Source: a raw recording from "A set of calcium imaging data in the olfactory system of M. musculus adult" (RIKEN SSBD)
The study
Two-photon GCaMP imaging in living adult mice of olfactory sensory neurons, their axon terminals in glomeruli, and mitral/tufted cells, comparing activity during nasal airflow and during odors at several dilutions.

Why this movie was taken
It is one trial of a concentration series with acetophenone, guaiacol and a blank. The mouse is tracheotomized and artificially sniffed, one cycle per 0.6 s (inferred). The signal is GCaMP3 (brighter when calcium rises) in mitral/tufted cells, inferred to be dendrites in glomeruli. Odor: acetophenone 1:900, read from the file label. Both panels show the same 493 x 24 µm strip (0.66 µm per pixel, enlarged 3x). Top: fluorescence, lightly smoothed. Bottom: dF/F against the mean of 48-53 s, 4 µm blur: black no change, red +30%, yellow +80%, white +150% or more, blue -25%, cyan -50%. 208 frames, 0.105 s apart, each the mean of 3 scans, cover 48.0-69.8 s of a 73 s recording. Odor onset, about 55 s, is inferred from signal timing in sampled trials; offset is not given. No motion or bleaching correction; detector offset not subtracted. Individual glomeruli are not labelled.

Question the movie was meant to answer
Does calcium in different parts of the strip change around the odor period, in which direction, when, and does it vary with the sniff cycle?

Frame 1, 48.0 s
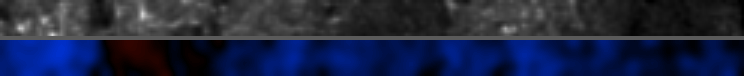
Mitral and tufted cells are the output neurons of the olfactory bulb. Each usually sends one apical dendrite into a single glomerulus, where axons of sensory neurons sharing one receptor type release glutamate onto it. Local interneurons and granule cells inhibit these cells, so an odor can raise or lower their calcium. Airflow alone can also drive them, because many sensory neurons respond to mechanical force as well as odorants (PMC7198493). The tracheotomy lets the experimenter set the nasal airflow, here about one sniff per 0.6 s, and acetophenone will be added at about 55 s.

No odor is present yet, and the dendrites are probably between sniff-driven calcium rises. GCaMP3 is below its 48-53 s mean along most of the strip, most strongly, by about 16%, in the bright, patchy dendritic tissue at one end; elsewhere the deficit is 5-10%. The adjacent region, across a dim gap, is instead at or slightly above its mean, so neighbouring areas, perhaps different glomeruli, are not in step. Since the baseline averages about eight sniffs, a trough in most dendrites and a different phase in this patch would explain the pattern. Slow drift or tissue movement could also do so, and one frame cannot separate them. Dim stretches may be gaps between glomeruli or weakly labelled neuropil.

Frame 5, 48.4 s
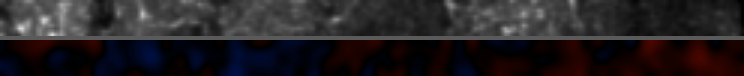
Airflow alone probably drives these dendrites through one calcium rise and the start of its fall, before any odor. In the bright dendritic tissue at one end, GCaMP3 climbs from about 16% below its mean to 13% above it within 0.2 s, holds for about 0.1 s, then drops back near the mean by 48.4 s. Most of the strip follows more weakly, and the dim far end is still slightly raised. This fits part of a 0.6 s sniff and supports the earlier idea of a trough, rather than slow drift.

The region across the gap does the reverse, dipping about 6% below its mean while its neighbours peak. Its sharp borders suggest a separate glomerulus whose output cells are inhibited, or excited later in the sniff; in other studies, mitral and tufted cells prefer different sniff phases, attributed to stronger inhibition of mitral cells (PMC7378796). Movement in depth could add to the rhythm, although structures hold their lateral positions. More cycles must show whether this repeats.

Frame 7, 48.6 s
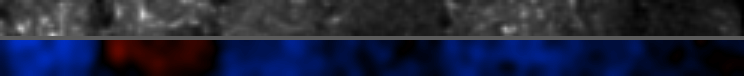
The dendrites have probably completed one airflow cycle. Across most of the strip calcium drops into its trough, while the region across the gap rises. At the bright end GCaMP3 goes from near its mean to about 10% below it within 0.1 s and deepens to about 14% below. The middle of the strip follows more weakly, and the dim far end returns to about its mean. The region across the gap switches from slightly below to about 6% above its mean in that same 0.1 s, then holds.

This nearly restores the 48.0 s pattern after about 0.6 s, matching one sniff and favouring a sniff-locked rhythm over drift. The raised region stops sharply at both edges, as expected if one glomerulus's output cells share their own input and timing. They could be excited later or released from inhibition as their neighbours quieten; calcium alone cannot say which. Sniff-linked movement in depth remains possible after one cycle.

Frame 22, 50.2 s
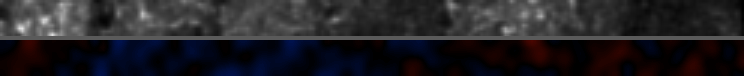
The dendrites keep cycling with the probable airflow drive before any odor, and the region across the gap keeps its opposite phase. Calcium across most of the strip peaks near 48.8 s, falls by 49.2 s, peaks again by 49.5 s and completes a further cycle with a peak near 50.0 s, consistent with a 0.6 s sniff. The bright end swings from about 16% below its mean to roughly 15% above; the region across the gap dips by 3-6% at the peaks and rises by about 5% between them. This repetition makes a chance fluctuation unlikely and supports a fixed difference in timing or inhibition, though rhythmic tissue movement would repeat too.

The weaker, mixed pattern at 50.2 s probably catches the dendrites between peak and trough, so it does not show the rhythm fading. At 49.7 s and now, dendrites toward the far end stay near or slightly above their mean while middle ones are lower. They may fall later in the sniff, but the difference is close to noise.

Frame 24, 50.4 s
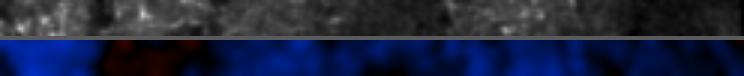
The dendrites enter another calcium trough, which confirms that the mixed pattern at 50.2 s was the start of a fall and not a fading rhythm. The probable airflow drive has passed, and calcium drops as input wanes or local inhibition takes over. The bright end goes from about its mean to 10% below within 0.1 s, then 15% below by 50.4 s. Middle dendrites, already low, level off sooner at about 10% below, while those toward the far end start higher and are still falling, which modestly supports their later timing.

The region across the gap rises to about 4% above its mean as its neighbours fall, and is back near its mean as they reach their lowest point. So small a difference, in one frame, cannot distinguish a brief excitation later in the sniff from release from inhibition while the neighbours are quiet. Over the cycles so far its peaks fall within 0.1 s of its neighbours' troughs, close to a mirror image. Rhythmic movement in depth is not excluded.

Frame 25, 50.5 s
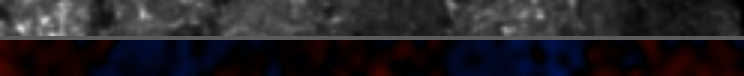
The dendrites start the next calcium rise, probably as the following airflow pulse reaches the sensory neurons, still before any odor. At the bright end GCaMP3 goes from about 15% below its mean to slightly above it within 0.1 s, and the middle and dim far end also recover to about their mean or just over.

The region across the gap again moves the opposite way, falling about 3% below its mean. Its decline may have begun while its neighbours were still deepening, but that step was only a few percent, so inhibition triggered by their new rise remains possible alongside later excitation.

The bright dendritic patch nearer the far end recovers only partly and stays a few percent below its mean, while tissue on both sides has caught up. The difference is small, but its borders match the patch itself, so it may be a single glomerulus whose output cells rise slightly later in the sniff. Movement in depth remains possible, though it would have to act oppositely on neighbouring regions.

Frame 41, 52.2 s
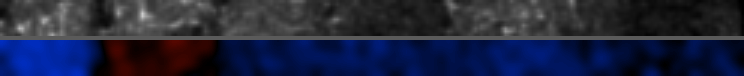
The dendrites run through nearly three more cycles before any odor, consistent with airflow driving them every 0.6 s. At the bright end calcium peaks near 50.6, 51.3 and 51.9 s, each time about 13-16% above its mean, and falls to about 13-16% below it at 51.0, 51.6 and 52.2 s. The swings are even, so each airflow pulse seems to drive these cells equally; the weaker states at 51.4 and 51.7 s lie between peak and trough.

The region across the gap again opposes its neighbours in every cycle, about 5% high in their troughs and 3-5% low at their peaks. Its weak, mixed state at 51.7 s falls midway through their rise, as a half-cycle offset predicts. Its output cells probably receive later excitation or stronger inhibition.

The patch nearer the far end rises and falls with the rest but still slightly later, so the lag at 50.5 s may be a small, lasting feature of its timing.

The bright end loses about a quarter of its fluorescence in 0.3 s. Rhythmic movement in depth could contribute to so regular a swing, but it does not readily explain opposite signs in adjoining regions.

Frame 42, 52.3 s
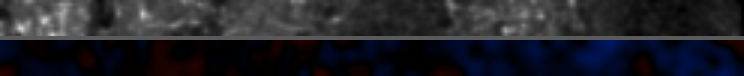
The dendrites are starting their next calcium rise, probably as the following airflow pulse reaches the nose, still before any odor. At the bright end GCaMP3 climbs from about 16% below its mean back to roughly the mean within 0.1 s. Its fine structures brighten in place with little change in shape, which argues against sideways movement and mildly against a large depth shift.

The region across the gap falls as its neighbours recover, from about 5% above its mean to about 1%, again opposing them. The part farther from the gap stays slightly raised, a difference too small to show that its dendrites differ in timing.

Recovery is also uneven along the strip. The middle is near its mean, but the far half, including the bright patch and the dim tissue beyond it, remains about 3-5% low. The lag at 50.5 s therefore recurs over a broader area, suggesting slightly later input or slower recovery there.

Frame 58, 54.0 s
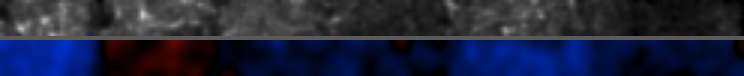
The dendrites go through about three more cycles in step with the probable airflow drive, still before any odor. Calcium troughs at 52.2, 52.8, 53.4 and 54.0 s fit one sniff per 0.6 s. At the bright end GCaMP3 is about 14% above its mean at 53.7 s and 15% below it by 54.0 s.

The region across the gap is slightly low at 53.2 and 53.7 s, when its neighbours are high, and 3-8% raised in each of their troughs. It keeps its sharp borders, so its output cells probably share one glomerulus with later excitation or stronger inhibition. At 52.6 s it is already rising while the patch nearer the far end has not finished falling, so both are briefly raised without breaking the half-cycle offset.

That patch was slightly low at 52.3 s but raised at 52.6 s, while the bright end was near its mean both times. Such a delay on both rise and fall fits output cells that are driven slightly later in each sniff. Repeated movement in depth is still not excluded.

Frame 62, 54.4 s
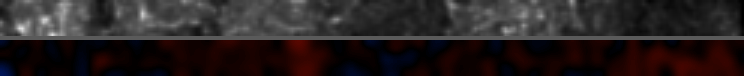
The dendrites go through one more rise and the start of its fall, probably driven by a single airflow pulse, in the last cycle or so before the expected odor. At the bright end GCaMP3 goes from about 15% below its mean at 54.0 s to 13% above by 54.2 s, and is back near its mean at 54.4 s.

The far half follows later. Its bright patch is still about 6% low at 54.1 s when the bright end has recovered, and peaks near 54.3 s; the dim tissue beyond it stays about 5% raised at 54.4 s. Delay on both rise and fall strengthens the case for slightly later input or slower kinetics there, as at 50.5 and 52.3 s, although tilting tissue could also stagger the signal.

The region across the gap falls to its mean by 54.1 s, dips about 3% while its neighbours peak, then recovers as they decline. Its opposite phase therefore persists up to the odor period, a rhythm against which any odor response must be judged.

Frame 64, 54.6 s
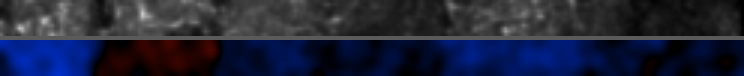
The dendrites drop into the trough of what is probably the last airflow cycle before the expected odor, 0.6 s after the trough at 54.0 s. At the bright end GCaMP3 falls from about its mean to 12% below within 0.1 s, then to 15% below.

The bright patch nearer the far end falls to about 8% below in that same 0.1 s, so the delayed fall seen at 54.4 s is now clear only in the dim tissue beyond it, which stays near its mean before slipping slightly below. The middle next to the opposing region also sinks more gradually.

The region across the gap rises to about 8% above its mean as its neighbours fall, then eases to 4% while they stay low or deepen. The same order occurred at 50.4 s, but a lead of one frame does not decide between a brief, later excitation and release from inhibition. Rhythmic movement in depth could still contribute. Nothing here exceeds the earlier airflow rhythm, so no odor response is evident.

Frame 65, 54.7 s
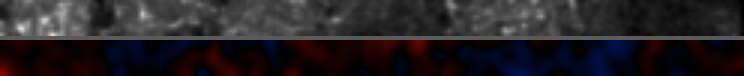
The dendrites begin their next calcium rise, 0.6 s after the recovery at 54.1 s, so the probable airflow drive stays on schedule just before the expected odor. At the bright end GCaMP3 climbs from 15% below its mean to slightly above it within 0.1 s, its fine structures brightening in place. The middle also moves from slightly low to about its mean.

The bright patch nearer the far end again lags slightly, still about 2% low, as in the rises at 50.5, 52.3 and 54.1 s. A small delay on the rise is therefore a repeatable feature; later input or longer-lasting inhibition could explain it.

The region across the gap falls as its neighbours recover, dipping just below its mean near the gap while its farther part stays weakly raised, a difference close to noise. Opposite steps in adjoining regions still allow some tissue movement, and no odor response is evident.

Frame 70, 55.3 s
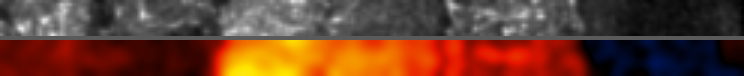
The odor has probably reached the sensory neurons, and their glutamate release now strongly drives some output-cell dendrites. After an ordinary airflow peak at 54.8 s, the next trough is cut short: at 55.2 s the bright end is only about 2% below its mean, where earlier troughs reached 15%, and the middle is already about 9% above. GCaMP3 in the middle dendrites nearest the opposing region then jumps within 0.1 s to about 65% above its mean. The dimmer stretch beyond reaches nearly 50%, and the patch nearer the far end goes from about 7% below to 23% above. The surge starts about 0.1 s before the next airflow rise was due, so odor drive seems to act earlier in the sniff than airflow alone.

The sharp boundaries suggest that glomeruli differ in receptor input. The bright end reaches about 15%, an airflow-peak value but at the time of a trough, so it too is probably being driven. The far dim tissue dips no more than before. The opposing region stays about 8% raised, as in a usual trough. Size and regional selectivity make movement alone unlikely. The far patch still rises about 0.1 s behind the middle.

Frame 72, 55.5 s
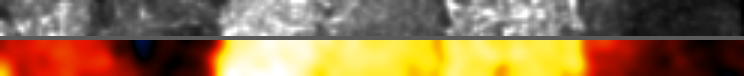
The odor-driven sensory input is still raising calcium in the responding dendrites, though the rise is slowing. Middle dendrites nearest the opposing region go from about 65% to 113%, then 136% above their mean, with parts near the top of the display range. The dimmer stretch reaches nearly 100%, and the patch nearer the far end catches up from 23% to about 97%. Its later climb extends its small lag. Decelerating growth fits calcium and GCaMP3 accumulating after a burst of glutamate release.

The bright end reaches about 32%, twice its airflow peaks, and a spot at its outer edge exceeds 60%, perhaps a few odor-driven dendrites. This rise need not be acetophenone-specific, because the same region also brightens during the odor period of the blank trial of this series, perhaps from residual odor or a change in delivered flow. The opposing region settles about 5% above its mean, so no extra odor-evoked inhibition is evident. Dim far tissue turns positive, most strongly beside the active patch, where weak activation or out-of-focus light from the patch could explain it.

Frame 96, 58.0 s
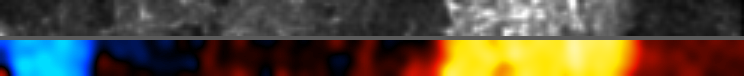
The odor responses now separate: middle dendrites lose their activation, far-patch dendrites sustain theirs, and bright-end dendrites become suppressed. Middle calcium peaks near 147% at 55.9 s, then decays with smaller sniff-timed humps to about its mean by 58.0 s, the dimmer stretch following. Sensory adaptation or growing local inhibition could explain this; odor ending cannot, because the far patch is still driven once per sniff. Its calcium peaks at about 120% near 56.0, 56.6, 57.2 and 57.8 s and falls to 65-75% between, so each sniff renews its input. These peaks come about 0.1 s earlier in the cycle than its airflow peaks did, and in other work excitation advances mitral firing within the sniff (PMC7378796).

The bright end peaks about 43% above its mean at 55.7 s, is about 22% below by 56.7 s and 44% below by 58.0 s, and its rhythm disappears. Lost sensory drive would explain both changes, as could strong inhibition; elsewhere, suppressed output cells nearly always also showed reduced glutamate input (PMC8059884). Selective dimming in place argues against movement. The opposing region stays within its airflow range.

Tissue beside the far patch reaches about 100% by 57.3 s, pulsing slightly after it and ending sharply, so it is probably activated itself. The dim far end now pulses with each sniff too, to about 15-28%.

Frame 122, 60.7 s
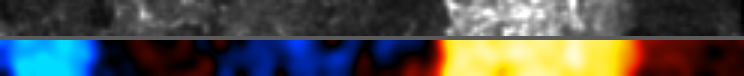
The odor-period pattern becomes steady: far-patch output cells stay active and sniff-locked, bright-end cells stay suppressed, and the middle dendrites slip from activation into mild suppression. GCaMP3 there is near its mean until 58.5 s, drops to about 7% below by 58.7 s, then stays roughly 6-14% low with only faint sniff pulses. Local inhibition outlasting the excitation could do this, as could adapted sensory neurons that no longer supply airflow drive; bleaching is a minor factor, because the no-odor trial shows no comparable loss over these seconds.

The far patch swings between about 70% and 115-120% above its mean once per 0.6 s without fading much. The tissue beside it pulses as strongly, about 0.08 s later, supporting real activation there. Sensory neurons therefore still deliver odor drive with every sniff. The dim far end pulses too, between about 5% and 28%.

The bright end holds at about 46% below with essentially no rhythm, even in the parts not clipped by the display, so it has lost its airflow drive or its response to it. Its outer-edge spot loses its activation by 59 s. The opposing region stays near its mean, with weak pulses now almost in step with the patch, which may be its own altered timing or scattered light.

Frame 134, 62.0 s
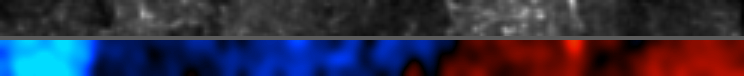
The odor-driven input to the far-patch output cells appears to fail, probably because odor delivery has ended, though offset time is not recorded. The patch dips from about 113% to 71% above its mean at 61.2 s, rebounds to about 108% at 61.4 s, then falls steadily to 13% by 62.0 s. The rebound fits one more sniff-driven pulse, but the next, due near 62.0 s, brings no recovery, so calcium is cleared without renewed glutamate drive. The patch fails at nearly the same time in the trial with weaker acetophenone, as expected if odor delivery ends on a fixed schedule. The tissue beside it barely rebounds and loses its activation first, suggesting weaker input; a thin bright process in the patch keeps up to about 35%.

The dim far end keeps its sniff-timed pulses, peaking at about 18% at 60.9 s and 30% at 61.5 s, dipping to 8%, then rising again as the patch fades. It is therefore still driven by each sniff, and need not be released from inhibition.

The bright end stays 46-47% below its mean without a rhythm, so its suppression outlasts the patch's excitation. The middle stays about 15% low, and the opposing region drifts to about 7% below its mean, so neither has recovered its earlier rhythm.

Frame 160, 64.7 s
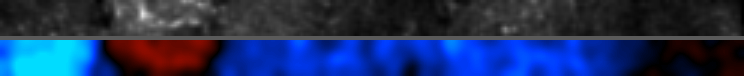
The odor-driven output cells of the far patch pass from excitation into suppression, repeating what the middle dendrites did earlier. GCaMP3 there drops from 13% above its mean to about 10% below within 0.4 s, then drifts more slowly to 23% below by 64.7 s, with the tissue beside it following to about half that depth. Adapted sensory neurons that no longer supply airflow drive, lingering local inhibition, or hyperpolarization after strong firing could explain this. Bleaching alone would not spare the opposing region and the dim far end, and the no-odor trial shows no such decline.

Those two regions show that the airflow rhythm continues. From 63.4 s the far end pulses to about 15% above its mean every 0.6 s and the opposing region to 11-13%, close to opposite phase. In the far patch, middle and bright end the same rhythm is nearly abolished. The sniffs therefore still arrive, but the suppressed output cells no longer follow them, which fits lost sensory drive or strong inhibition. Since all regions share the same tissue, it also argues against rhythmic movement as the main source of the signal.

The middle stays roughly 18% low. The bright end remains 47-48% below, so its inhibition or loss of drive lasts for seconds after the patch's excitation ends.

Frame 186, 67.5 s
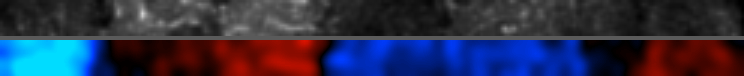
The middle output-cell dendrites beside the opposing region emerge from their post-odor suppression one sniff at a time. GCaMP3 there is about 20% below its mean in the trough at 65.3 s, and successive pulses peak at about -5% near 65.6 s, +4% at 66.1 s, +17% at 66.7 s and +23% at 67.4 s. Bleaching cannot produce such a rise, which suggests that sensory drive has returned or inhibition has lifted.

The returning rhythm is not the old one. The opposing region peaks at 65.9, 66.5 and 67.2 s, each sniff reaching 15-19%, and the middle now peaks about 0.2 s after it rather than half a cycle away. Since the opposing region and far end keep their pre-odor timing, the middle cells have advanced by about 0.15 s within the sniff, as expected if they are now excited more strongly or inhibited less. The dim far end is about 11% raised at 67.5 s, in one of its sniff pulses.

Recovery stops sharply at the dimmer stretch, which stays 16-20% low and is probably another glomerulus; it also responds separately from the middle in a guaiacol trial. The far patch remains roughly 20% low and the bright end 48% low, so suppression ends at different times in different regions.

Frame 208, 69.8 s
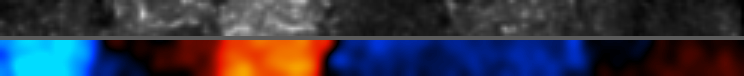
The middle output-cell dendrites overshoot their pre-odor activity. GCaMP3 there peaks at about 36% above its mean at 67.9 s, 43% at 68.5 s, 53% at 69.2 s and about 50% at 69.8 s, far beyond their 8-15% airflow peaks before the odor. It falls to about 8-14% between these peaks, once per sniff, so each 0.6 s airflow pulse now drives these cells two to three times as strongly. Rebound excitability, recovered sensory input or weakened inhibition from silenced neighbours could explain this. Brightening in place within sharp borders argues against movement.

The opposing region also pulses higher, to 20% at 69.0 and 69.6 s, each time about 0.2 s before the middle peaks, so the two overlap but keep their own timing. The far end is near its mean at 69.1 s and about 18% raised at 69.3 s, later than both. One airflow pulse thus reaches the output of different regions at different times.

The dimmer stretch and far patch stay roughly 10-20% low, with a faint sniff rhythm returning, and the bright end remains 48% low without one. The odor's after-effects therefore differ between regions, probably glomeruli, and outlast this movie.

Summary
Mitral and tufted cells receive glutamate from receptor-specific sensory axons in glomeruli, while local interneurons restrain them, so calcium reflects airflow, odor and inhibition together. From 48.0 to about 55.1 s, GCaMP3 rose and fell every 0.60 s, by about 15% either way at the bright end and less elsewhere, probably driven by airflow; the region across the gap ran half a cycle out of phase. Near 55.2 s, odor input probably arrived. Middle dendrites reached about 147% above their mean by 55.9 s, then returned to it by 58.0 s. The far patch pulsed with every sniff between about 65% and 120% until 61.4 s, then fell below its mean by 62.3 s. The bright end rose to about 43%, then sank to 44-48% below, lost its rhythm and stayed there through 69.8 s. After mild suppression, the middle rebounded one sniff at a time to about 50% by 69.2 s. Neighbouring regions, probably glomeruli, therefore differed in the sign, duration, sniff timing and after-effects of their responses, as expected if receptor input, adaptation and inhibition differ between them.

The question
Largely answered for this trial. Calcium clearly changes around the odor period, and its direction depends on region. At 58.0 s the far patch is strongly excited, the bright end suppressed, and the region across the gap within its airflow range; at 69.8 s the middle is raised while the bright end remains low. Calcium also varies with the sniff cycle before, during and after the odor: the far patch, its neighbour and the far end pulse every 0.6 s through the odor, and the far patch peaks about 0.1 s earlier in the cycle than before it. Suppression removes the rhythm from the bright end, and almost from the far patch, while other regions keep it, so tissue movement cannot be its main source. The no-odor trial keeps the airflow rhythm and lacks the suppression and rebound, whereas acetophenone at 1:2700 reproduces the main responses; the bright end's first rise is less specific, because it also occurs in the blank. No sniff trace or odor times are recorded, and single trials cannot establish concentration dependence.

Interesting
1. The region across the gap peaks about 0.3 s after its neighbours in every pre-odor cycle, and likewise, by 0.2-0.3 s, in the other trials examined. Its output cells may be excited later or inhibited by neighbours. Confidence is high for the timing, low for the cause. Record the sniff valve, image sensory terminals and output dendrites together, vary sniff rate, then block local inhibition.

2. Bright-end suppression outlasts the far patch's excitation by at least eight seconds, and the airflow rhythm vanishes with it. Lingering inhibition or lost sensory drive could explain it; in other work, suppressed output cells nearly always also lost glutamate input (PMC8059884), which favours the second. Confidence is high that the change is neural, because it recurs at 1:2700 and is absent from the blank, but low for the cause. Image glutamate or sensory terminals alongside output dendrites, and record for longer.

3. The middle passes from excitation through suppression to a late rebound in which each sniff drives it two to three times as strongly, and about 0.15 s earlier, than before the odor, while the adjacent dimmer stretch stays low. The rebound recurs with weaker acetophenone, starting about three seconds sooner, as expected if recovery from odor sets its time. Rebound excitability, recovered input or released inhibition could explain it. Confidence is good that it occurs, low for the cause. Repeat across concentrations, vary odor duration, and silence the bright end's or far patch's glomeruli optogenetically.

